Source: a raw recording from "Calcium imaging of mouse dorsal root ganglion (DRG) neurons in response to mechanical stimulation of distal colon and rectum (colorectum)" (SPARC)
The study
The authors image whole dorsal root ganglia (DRG), ex vivo and still connected to the colorectum, while stimulating the colorectum by distension, mucosal shear (20-30 ml/min) and chemicals, to characterize colorectal afferents and locate them among ganglia.

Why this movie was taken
It is one of many recordings covering different ganglia, mice and stimuli; nobody chose it for what it shows. It films the T12 DRG of a male mouse, 18 weeks, zymosan group (treatment not explained). The file name indicates mucosal shear; 'Lyr2' may mean a second focal layer (unsure). VGLUT2 sensory neurons express GCaMP6f (brighter when calcium rises); only a small share serve the colon. Widefield. Top: fluorescence as deposited, reduced in size. Bottom: same field, aligned, each spot's rise over its baseline relative to its surroundings (black none, white 4%), lightly smoothed in space and time. It hides field-wide changes; focus shifts, movement or debris can light it up, and rings or crescents during shifts are probably dust. 175 frames, one in 12 of 2100 kept, about 0.2 s apart over about 35 s (timed from this mouse's other recordings); brief events can be missed. Stimulus onset and scale are not recorded.

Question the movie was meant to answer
Do any neurons in this ganglion change their calcium signal during mucosal shear, and if so which and when?

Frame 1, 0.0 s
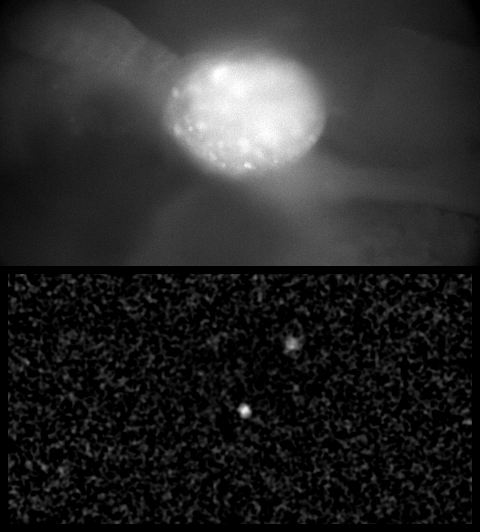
This is a thoracic sensory ganglion, T12, still wired to the colorectum. It appears as a bright oval of packed neuronal cell bodies, with paler nerve trunks leaving at opposite ends. Each sensory neuron has one axon that splits, one branch running to the periphery and the other to the spinal cord. When fluid shears the mucosa, mechanically sensitive endings may fire. Spikes that reach the soma open voltage-gated calcium channels, and GCaMP6f brightens within a fraction of a second; in DRG somata it usually returns to baseline within 1 to 2 s as calcium is cleared (PMC6513768). Only a few of these VGLUT2 neurons should serve the colon, so the experiment looks for rare responders among many silent cells.

Most of the ganglion is quiet relative to its surroundings. The bright somata along its lower margin show no matching rise, so their brightness probably reflects resting calcium, indicator level or focus. One compact, soma-sized spot in the lower half of the ganglion, close to those somata, is already clearly above its baseline, probably a neuron with raised calcium. A weaker, more diffuse spot inside the upper part is less certain and could be a deeper cell or movement. With stimulus onset unknown, the lower signal could be shear-evoked, spontaneous or left over from earlier activity; its time course will help.

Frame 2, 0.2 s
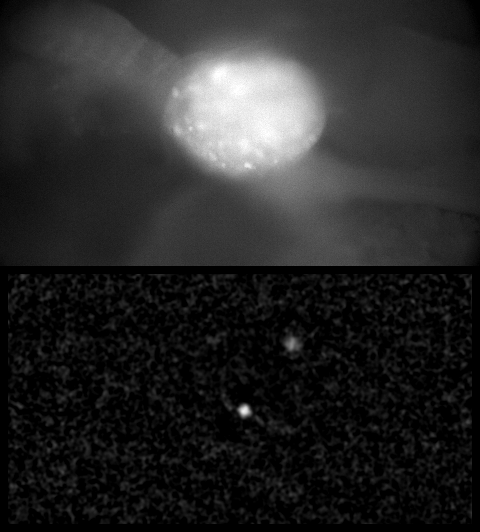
The neuron picked out at the start still holds raised calcium: its spot keeps the same soma size and place and is about as bright after 0.2 s. That persistence makes random noise unlikely, but the interval is too short to separate continued firing from slow clearance after an earlier burst, since GCaMP6f would not have faded far in this time.

This cell coincides with a soma that is also visible in the plain fluorescence, among the bright cells of the lower ganglion, as expected if the signal comes from a real cell body. The weaker spot in the upper part also persists, broad and dim, which suits an out-of-focus, deeper neuron but does not prove one.

Faint streaks flank the active soma roughly along the line between the nerve trunks; they could be axons, but barely exceed the noise. No new neuron has joined, so nothing here marks shear onset.

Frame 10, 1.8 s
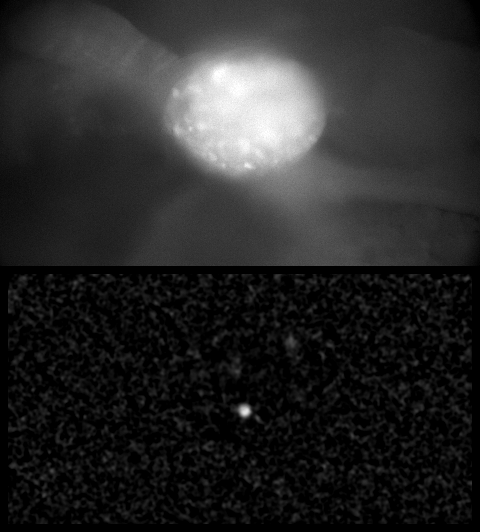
The two active spots now part ways: the compact neuron holds its calcium high, while the weaker one in the upper part of the ganglion is losing its signal. The compact soma dims little, if at all, over 1.6 s. A brief burst before the recording should have largely faded by now, so this cell is probably still firing, though slow clearance after a large calcium load could also hold the signal up.

The weaker spot fades steadily in place to a faint remnant. That fits a neuron that stopped firing, or is slowing, while pumps and mitochondria clear its calcium. A field-wide focus shift would not easily spare its neighbour, so calcium decay is now more likely, though local movement remains possible.

One streak beside the active soma persists in the same place, modestly strengthening the axon idea; the other has weakened into the noise. A faint patch between the two cells is too close to background to call a new responder.

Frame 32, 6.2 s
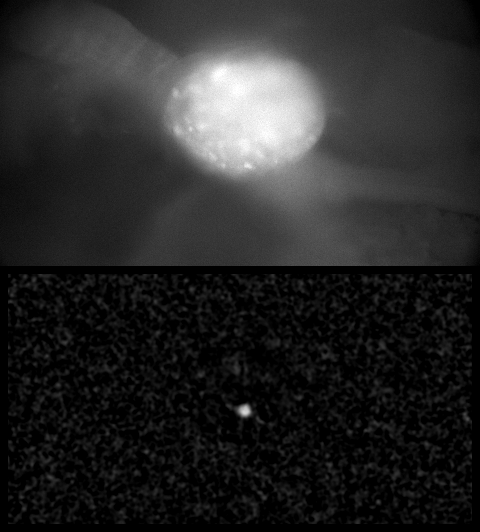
A second neuron fires briefly at the lower margin of the ganglion while the first holds its calcium high. A small, sharp, filled spot appears beside and below the first soma at about 2.6 s, peaks near 2.8 to 3.0 s and is gone by about 3.4 s, then returns more weakly around 4.0 to 4.6 s in the same place. A quick rise and a fall in under a second, twice in one soma, fit short spike bursts separated by calcium clearance. The field is still at this time, so movement is an unlikely cause.

The first neuron dims only slightly over more than four seconds, so leftover signal from a brief burst is now a poor explanation. Ongoing firing is more likely, as in slowly adapting mechanosensitive afferents that keep firing during a maintained stimulus. Spontaneous discharge, or calcium held up without spikes, would look similar.

The weaker spot in the upper ganglion sinks into the background by about 4 to 5 s, slow for clearance after one short burst. That fits firing that tapered off or a large calcium load, if it is a neuron.

Streaks recur on both sides of the first soma, which favours axon but not decisively. The dim patch between the two first-seen cells also keeps recurring in place, perhaps a deeper neuron.

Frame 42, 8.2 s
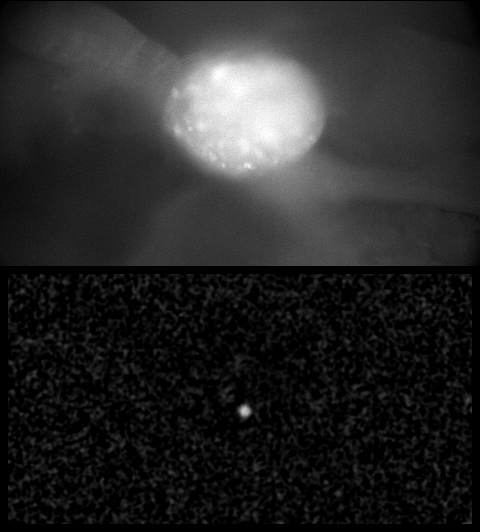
The compact neuron still carries raised calcium after another two seconds, so the case for sustained firing holds, but its signal is now slightly lower and the soma spot looks rounder and tighter. This slow decline could mean that firing is adapting, or simply that calcium is drifting back toward baseline.

The streak on the side of the lower nerve trunk stays visible until about 7.2 s, when it briefly reaches farther toward the trunk, then is lost in the noise by about 7.6 to 8.2 s, along with its fainter counterpart. If it is this cell's axon, its signal fading before the soma's would make sense: a thin process, with much membrane for its volume, clears calcium faster when spikes slow. A small tissue or focus shift could also hide so weak a line, so the axon reading stays tentative.

The dim patch above this neuron only flickers near background, and no new responder appears, so nothing yet marks shear onset.

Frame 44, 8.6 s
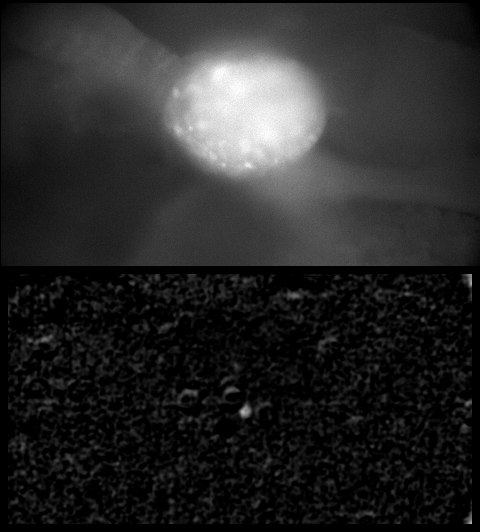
The tissue has probably moved or shifted focus, and no new neuron has clearly been recruited. From 8.4 s, stronger at 8.6 s, hollow crescents bulging the same way appear together beside the active neuron, with weaker streaks well outside the ganglion. Rising soma calcium should fill compact cell bodies, whereas fixed dust produces such paired bright and dark edges when the tissue slides beneath it. The pull could come from flow starting in the attached colorectum, or from gut contraction or bath movement, so this does not date shear onset.

The compact neuron still carries raised calcium, but its spot is now slightly dimmer and teardrop-shaped. That change came within 0.4 s, alongside the shift and with dark edges nearby, so it need not mean slower firing.

The dim patch higher in the ganglion, whose recurrence suggested a deeper neuron, is not itself one of these crescents: the nearest arc opens just below it, and the patch stays faintly visible above. A deep neuron with modestly raised calcium therefore remains possible there, although so weak a signal proves little.

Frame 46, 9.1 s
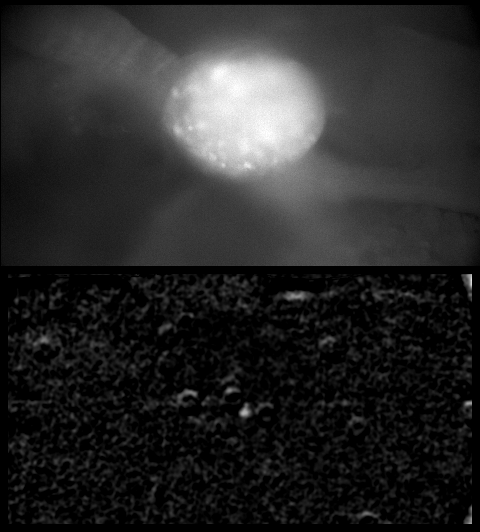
No neuron has clearly joined in. The ganglion is still being carried along as a whole, probably by a pull from the attached tissue or bath. The crescents beside the active neuron sharpen and others outside the ganglion persist, mostly bright above and dark below. The edge of the recorded field also slips downward relative to the ganglion, as if the recording had already been stabilised on it, so fixed dust would sweep down across the tissue and leave just such edges.

The compact neuron stays well above baseline with no clear rise or fall, so its calcium is probably still raised. Its spot becomes pear-shaped, with a broad lower part and a small knob above. Soma calcium should not redistribute this way in half a second, so motion or nearby dust probably distorts it, and firing rate cannot be judged now. The movement alone does not date shear onset.

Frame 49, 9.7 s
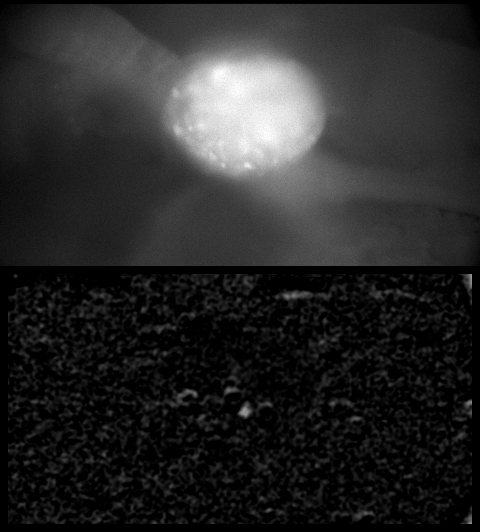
The displacement of the ganglion is easing, and the compact neuron still carries raised calcium as it does so. From 9.3 to 9.7 s the crescents outside the ganglion weaken, some of them into the noise, and the edge of the recorded field creeps slightly back. The tissue has probably begun to recoil as the pull relaxes, though the return is incomplete, because the crescents inside the ganglion dim only a little.

The active soma keeps its place in the ganglion and remains filled rather than hollow, which supports a real calcium signal that began before the movement. It looks slightly dimmer, and its pear shape has become blockier. Since the distortion persists, this small drop cannot be read as slower firing. Sustained discharge remains the likeliest explanation for calcium held up this long, but nothing ties it to shear.

No other neuron lights up, so the movement, whatever caused it, has not visibly recruited new afferents so far.

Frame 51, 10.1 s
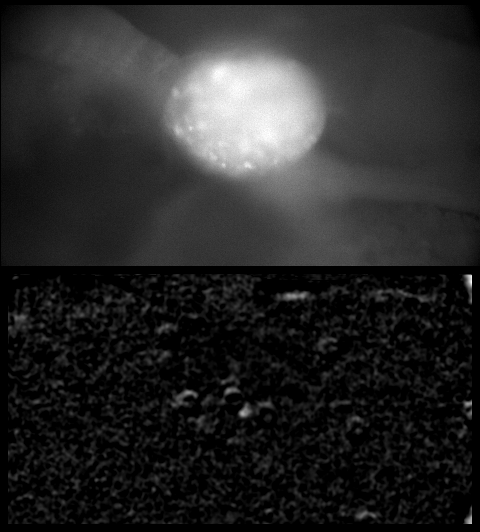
The ganglion is displaced again, and still no other neuron has clearly responded. At 9.9 s little changes, but by 10.1 s the edge of the recorded field slips further down and now also sideways relative to the ganglion, and the crescents beside the active neuron sharpen. The recoil I proposed at 9.7 s was therefore at most a brief pause. A renewed pull in a slightly different direction, from gut, trunk or bath, would explain this.

Faint arcs and patches emerge almost together at the ganglion's margin, over the upper nerve trunk and outside the tissue. Shared timing across places with and without cell bodies points to movement over dust, not to afferent recruitment.

The compact neuron's calcium remains raised. Its spot is no dimmer, but the brightest part has moved toward one lower side. That lopsidedness is probably motion, so the signal still supports sustained firing without revealing its rate or linking it to shear.

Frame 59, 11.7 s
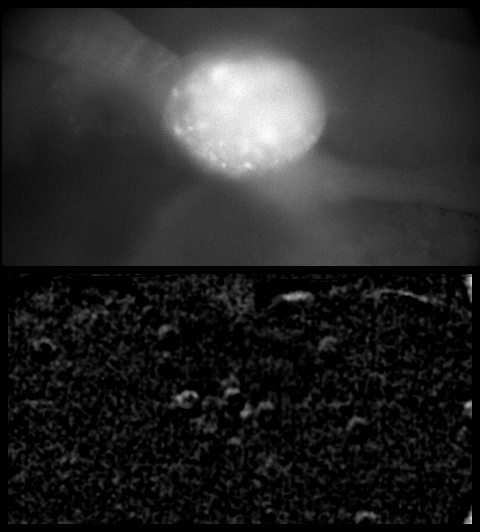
The active neuron's signal has weakened during renewed movement of the ganglion, and no new neuron has clearly joined in. The compact spot is still filled and in place, but it is smaller and hooked, and from about 11.1 s it is little brighter than the crescents beside it. Its calcium may be falling as firing slows, continuing the decline seen before the movement. However, the dark side of a neighbouring crescent now lies against it, so a dust shadow could be masking part of the cell. If the signal recovers when the tissue returns, masking becomes likelier.

The ganglion's displacement wavers rather than building smoothly: the field edge eases back around 10.7 s, then ends further down and sideways by 11.7 s. Repeated tugging from gut, trunk or bath would do this. The crescent near the bright marginal somata curls into a near-ring, while another ring appears well outside the ganglion at 11.7 s, where no somata are expected. Both therefore suggest motion, not recruitment, and shear onset remains undated.

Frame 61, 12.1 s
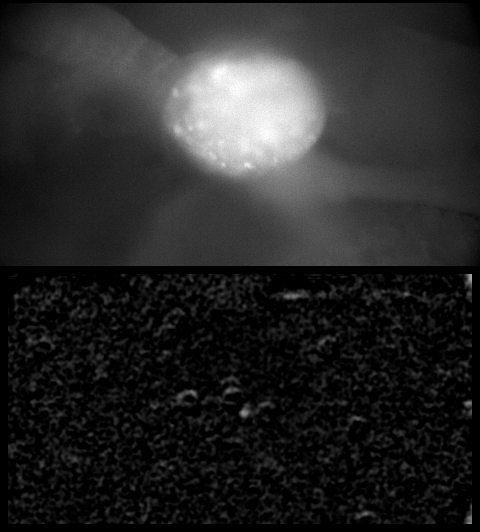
The active neuron's calcium is still raised, so the weakening seen up to 11.7 s was probably at least partly masking by movement, not simply slower firing. As the ganglion recoils, mostly between 11.9 and 12.1 s, the hooked spot fills out into a compact, soma-sized one and again stands out above the crescents beside it. This is the recovery I said would favour masking. A fresh burst of spikes could also lift calcium this fast, but its coincidence with the tissue's return makes that less likely.

The recoil shows in the recorded field's edge, which slips back up and sideways relative to the ganglion, while the ring near the marginal somata opens into an arc and arcs outside the tissue fade. Such joint fading fits a relaxing pull, not calcium clearance in many cells. Crescents still flank the neuron, so the return is incomplete and its firing rate remains uncertain. No new neuron has joined, and nothing dates shear onset.

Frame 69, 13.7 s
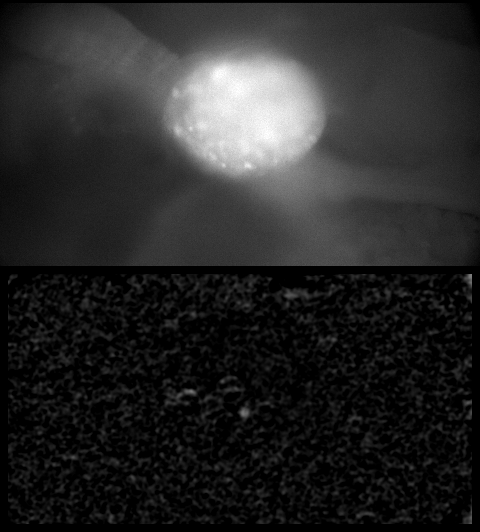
The lower-margin neuron probably fires another short burst while the ganglion is still settling. A compact spot in the same place as its bursts at 2.8 and 4.4 s is absent at 12.1 s, clear at 12.3 s, strongest near 12.5 s and nearly gone by 13.1 s. It rises before the brief renewed tug at about 12.5 s, and larger displacement at 11.7 s lit nothing there, so spikes explain it better than sliding dust, though movement makes this burst less certain than the earlier ones.

The first neuron still holds raised calcium. The crescents stay strong until about 13.1 s, then fade by 13.7 s, so the pull relaxes late and in a wavering way. As they fade, the first soma does not disappear with them but becomes a rounder, filled spot, once more the most distinct signal in the ganglion. That supports masking as part of the earlier hooked shape. It is slightly dimmer than at 12.1 s, so firing may be adapting slowly, although residual arcs show that the return is incomplete.

A small spot near the upper nerve trunk, well outside the ganglion, comes and goes around 12.7 to 13.1 s, more likely debris than a neuron. Shear onset stays undated.

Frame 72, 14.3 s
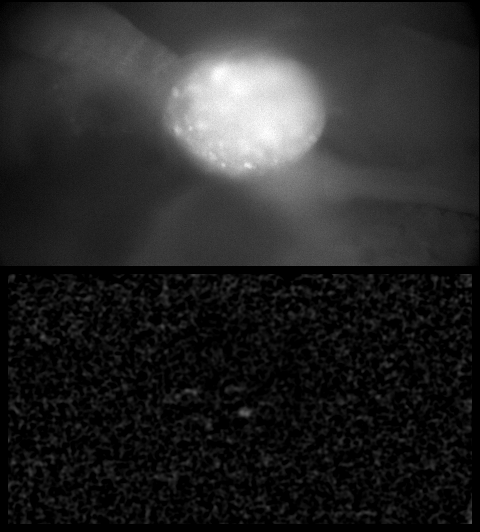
The ganglion is settling close to its earlier position, and the compact neuron still holds raised calcium with less motion to confuse it. From 13.7 to 14.3 s the crescents toward the upper trunk and above this cell weaken, and the outer arc of the pair above it sinks into the noise. The active soma stays filled and in place, now clearly the strongest signal in the ganglion, as expected if its calcium signal is independent of the pull.

The soma also dims slightly and becomes wider than tall. With the movement easing, a small real fall in calcium from slowly adapting firing becomes more plausible. However, the flattening is probably residual displacement or noise, so the loss may not be biological. Calcium still raised after 14 s favours continued discharge over slow clearance of one burst.

Faint specks below and beside the soma only flicker, so no new neuron has joined and nothing marks shear onset.

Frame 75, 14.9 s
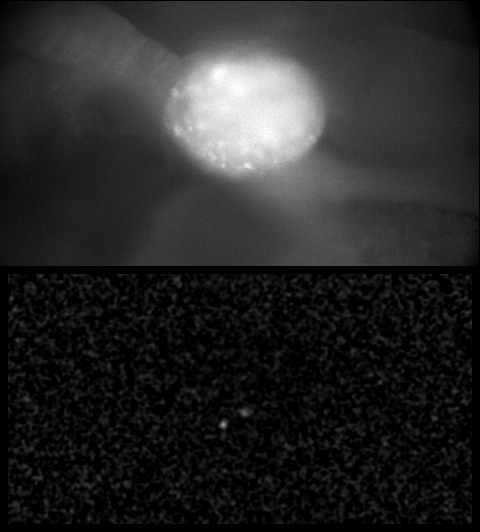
The lower-margin neuron fires again, more strongly than before. At 14.9 s its compact, filled spot stands out among the in-focus bright somata, where 14.5 s showed nothing and 14.7 s only a hint. A rise within a few tenths of a second fits a burst of spikes opening calcium channels in the soma, which GCaMP6f reports quickly. The place matches the brief transients near 2.8, 4.4 and 12.5 s, so this is probably one intermittently active cell rather than a newly recruited one. Its signal already exceeds that of the first neuron, and its smaller, sharper spot suits a smaller or shallower cell.

Movement is a weaker explanation. The crescents beside the ganglion's upper half have faded into the noise by now, and neighbouring bright somata do not light up with this cell.

The first neuron stays above baseline, slightly dimmer and uneven in shape, consistent with slow adaptation. The two cells therefore differ in timing: one is sustained, the other fires in bouts. Because this cell was already bursting before the ganglion moved, the new bout cannot by itself date shear reaching its ending; spontaneous bursting would look the same.

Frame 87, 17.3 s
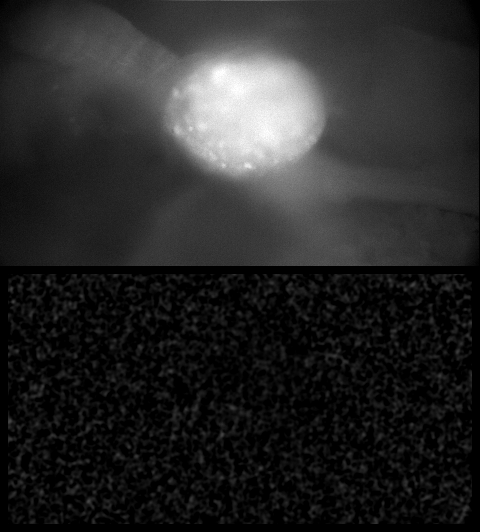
The lower-margin neuron keeps its calcium up for about a second and then clears it. Its compact spot stays in place, dips slightly near 15.5 s and recovers by 15.9 s, as if two short spike trains followed each other. It then weakens through 16.3 s, is faint at 16.9 s and is lost in the noise by about 17.3 to 17.5 s. A fall over one to two seconds fits pumps and mitochondria removing calcium after firing stops, as in other DRG somata imaged with this indicator (PMC6513768).

The first neuron also sinks toward background by 17.3 s, but differently. Its signal slides down smoothly, without a break at the second cell's bout, continuing the decline under way since the ganglion moved. The two cells therefore need not share a drive: one burst and cleared, while the other probably let a long discharge, or calcium held up without many spikes, run down. A slow focus drift could add to the first cell's decline, although the sharpness of the ganglion changes little here. No other neuron clearly responds, so nothing marks shear.

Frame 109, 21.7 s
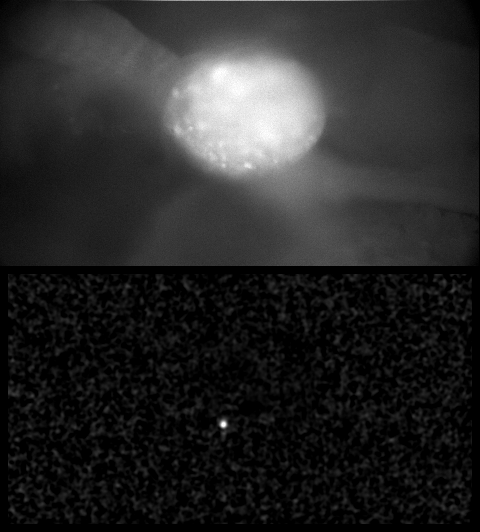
The lower-margin neuron starts a new and longer bout of firing. Its soma shows no signal from about 17.5 s to 19.9 s. By 20.1 s its compact, filled spot reappears among the in-focus bright somata in exactly the same place, still bright at 20.9 s and stronger by 21.7 s, now near the top of the 4% scale. A rise that continues for over a second suggests repeated spikes adding calcium faster than it is cleared, unlike its earlier brief transients.

A faint speck just below this soma is already present while the soma is silent, and hardly changes when the bout begins. It is therefore unlikely to be this cell's axon reporting the same spikes; a neighbour or a slight drift in local baseline fits better.

The neuron that was active from the start has run down to baseline and stays there, and no crescents appear. One cell falling silent while the other fires hard argues against a focus shift as the source of either signal. Renewed shear acting on this cell's ending could drive the new bout, but so could spontaneous bursting, and with stimulus timing unknown the movie cannot separate them.

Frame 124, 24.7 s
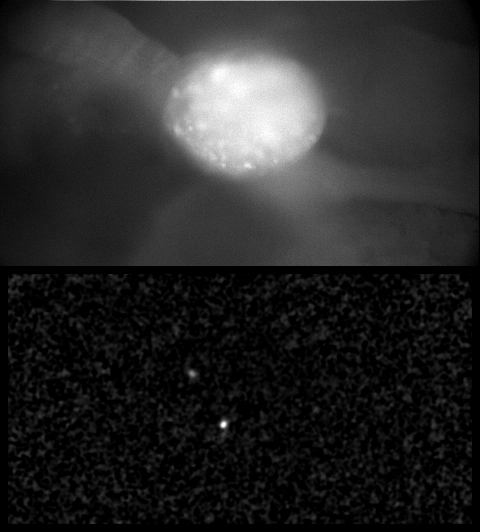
A further neuron has probably begun to fire, on the side of the ganglion nearest the upper nerve trunk. It is only a hint at 23.7 s, clear by 24.1 s and near its strongest at 24.5 to 24.7 s. A filled, soma-sized signal that builds over about a second fits repeated spikes adding calcium. The spot is dimmer than the lower-margin soma but about as compact, so its depth cannot be judged from its sharpness.

The lower-margin neuron meanwhile stays near the top of the scale, now more than four seconds into its bout. Earlier it cleared its calcium in one to two seconds, so it is probably still firing; a plateau could be hidden by the display limit.

A fainter, diffuse patch in the upper ganglion emerges alongside at 23.7 to 24.1 s and has weakened by 24.7 s. It lies where the weak upper spot faded during the first five seconds, and is as broad as that one, so the same deep neuron has probably fired again. This return, without crescents, makes a real cell likelier than movement. Near-coincident onsets in two cells hint at shared drive such as shear, but chance would also do. The neuron active from the start remains silent.

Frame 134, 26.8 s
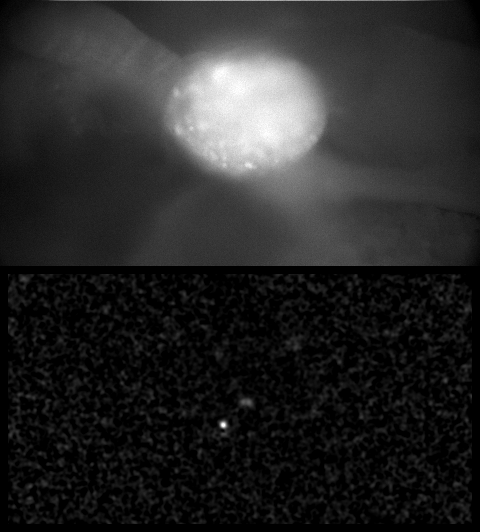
The neuron near the upper trunk has cleared its calcium, while the lower-margin neuron is probably still firing. The former's spot weakens in place at 25.1 s, is barely visible at 25.3 s and is lost by about 25.7 s. That short rise and roughly one-second fall fit a brief spike burst followed by calcium removal. The lower-margin soma stays near the top of the scale, now more than six seconds into its bout, so only one of these cells shows sustained activity here.

The diffuse upper neuron fires again, strongest around 25.9 to 26.1 s, then weakens. Repeated rises in the same place fit a deep cell bursting every couple of seconds, though it remains faint.

From about 26.4 s, and clear by 26.8 s, a new signal appears above the lower-margin neuron. It lies beside the first neuron, about one soma diameter away, so a neighbour is likelier than that cell refiring. Its arched shape and dark underside recall the earlier movement, but the dust crescents inside and outside the ganglion do not return with it. A neuron whose lower edge borders the first cell's now quiet soma is therefore the better explanation, although its odd outline leaves doubt.

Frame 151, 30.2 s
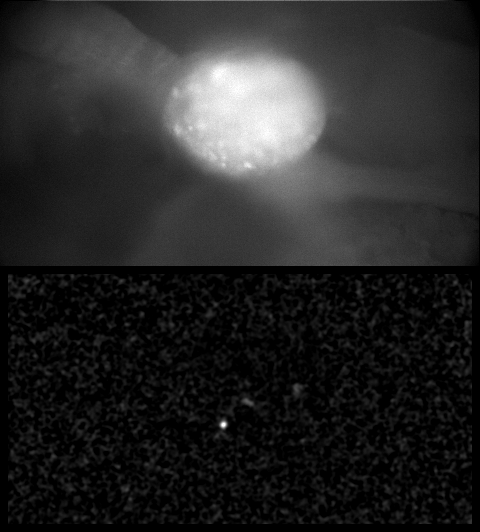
Another neuron has probably fired, in the part of the ganglion facing the lower nerve trunk and away from the cells seen so far. It is absent at 26.8 s, dim at 27.4 s, strongest around 28.0 to 29.0 s and down to about half by 30.2 s. A filled spot that builds in about a second and fades more slowly, without a hollow edge, fits a short spike train, perhaps trailing off, followed by calcium removal. Its broader spot suggests a deeper cell than the lower-margin one.

The lower-margin neuron stays near the top of the scale, now about ten seconds into its bout, so sustained firing remains likeliest. These differing durations could reflect slowly and rapidly adapting afferents, but separate spontaneous firing would also fit.

The diffuse upper neuron gives another burst around 27.6 to 28.0 s, then fades into the background by about 30 s. The signal beside the first neuron dips near 28.2 s, recovers by 29 s and keeps the same place as a slanted bar. Persisting for over three seconds while no crescents appear elsewhere, it fits a neighbouring neuron holding raised calcium better than movement. Nothing dates shear onset.

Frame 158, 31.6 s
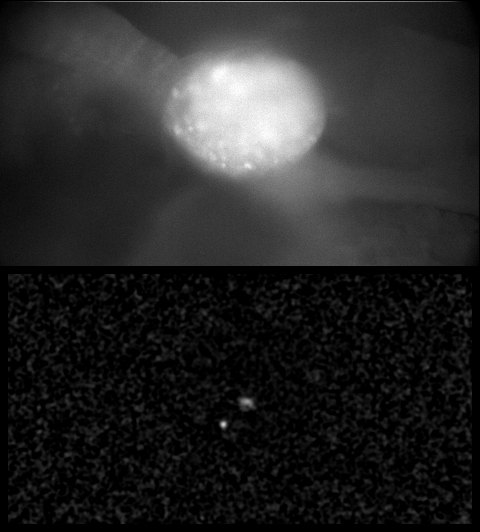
The lower-margin neuron is probably slowing its firing after about eleven seconds. Its soma keeps its place and sharp focus but drops below the top of the display scale from about 31.0 s, and it is clearly dimmer, though still well above baseline, by 31.6 s. A partial, gradual loss suits adaptation, with fewer spikes so that calcium clearance gains on entry. Its earlier bouts each lasted only a second or two, so this one could be ending too.

The signal beside the first neuron strengthens and broadens, mostly from 31.2 to 31.6 s, and fills in. It keeps exactly the place it has held since 26.8 s, about one soma diameter from the first cell, and the dust crescents stay absent while the field moves by only a trace. Rising calcium in a neighbouring neuron is therefore the likeliest reading, with the first cell itself less likely.

The neuron facing the lower trunk is lost by about 31.2 s, completing its transient of about four seconds. Opposite trends in the two remaining signals argue against one shared drive, but do not exclude shear.

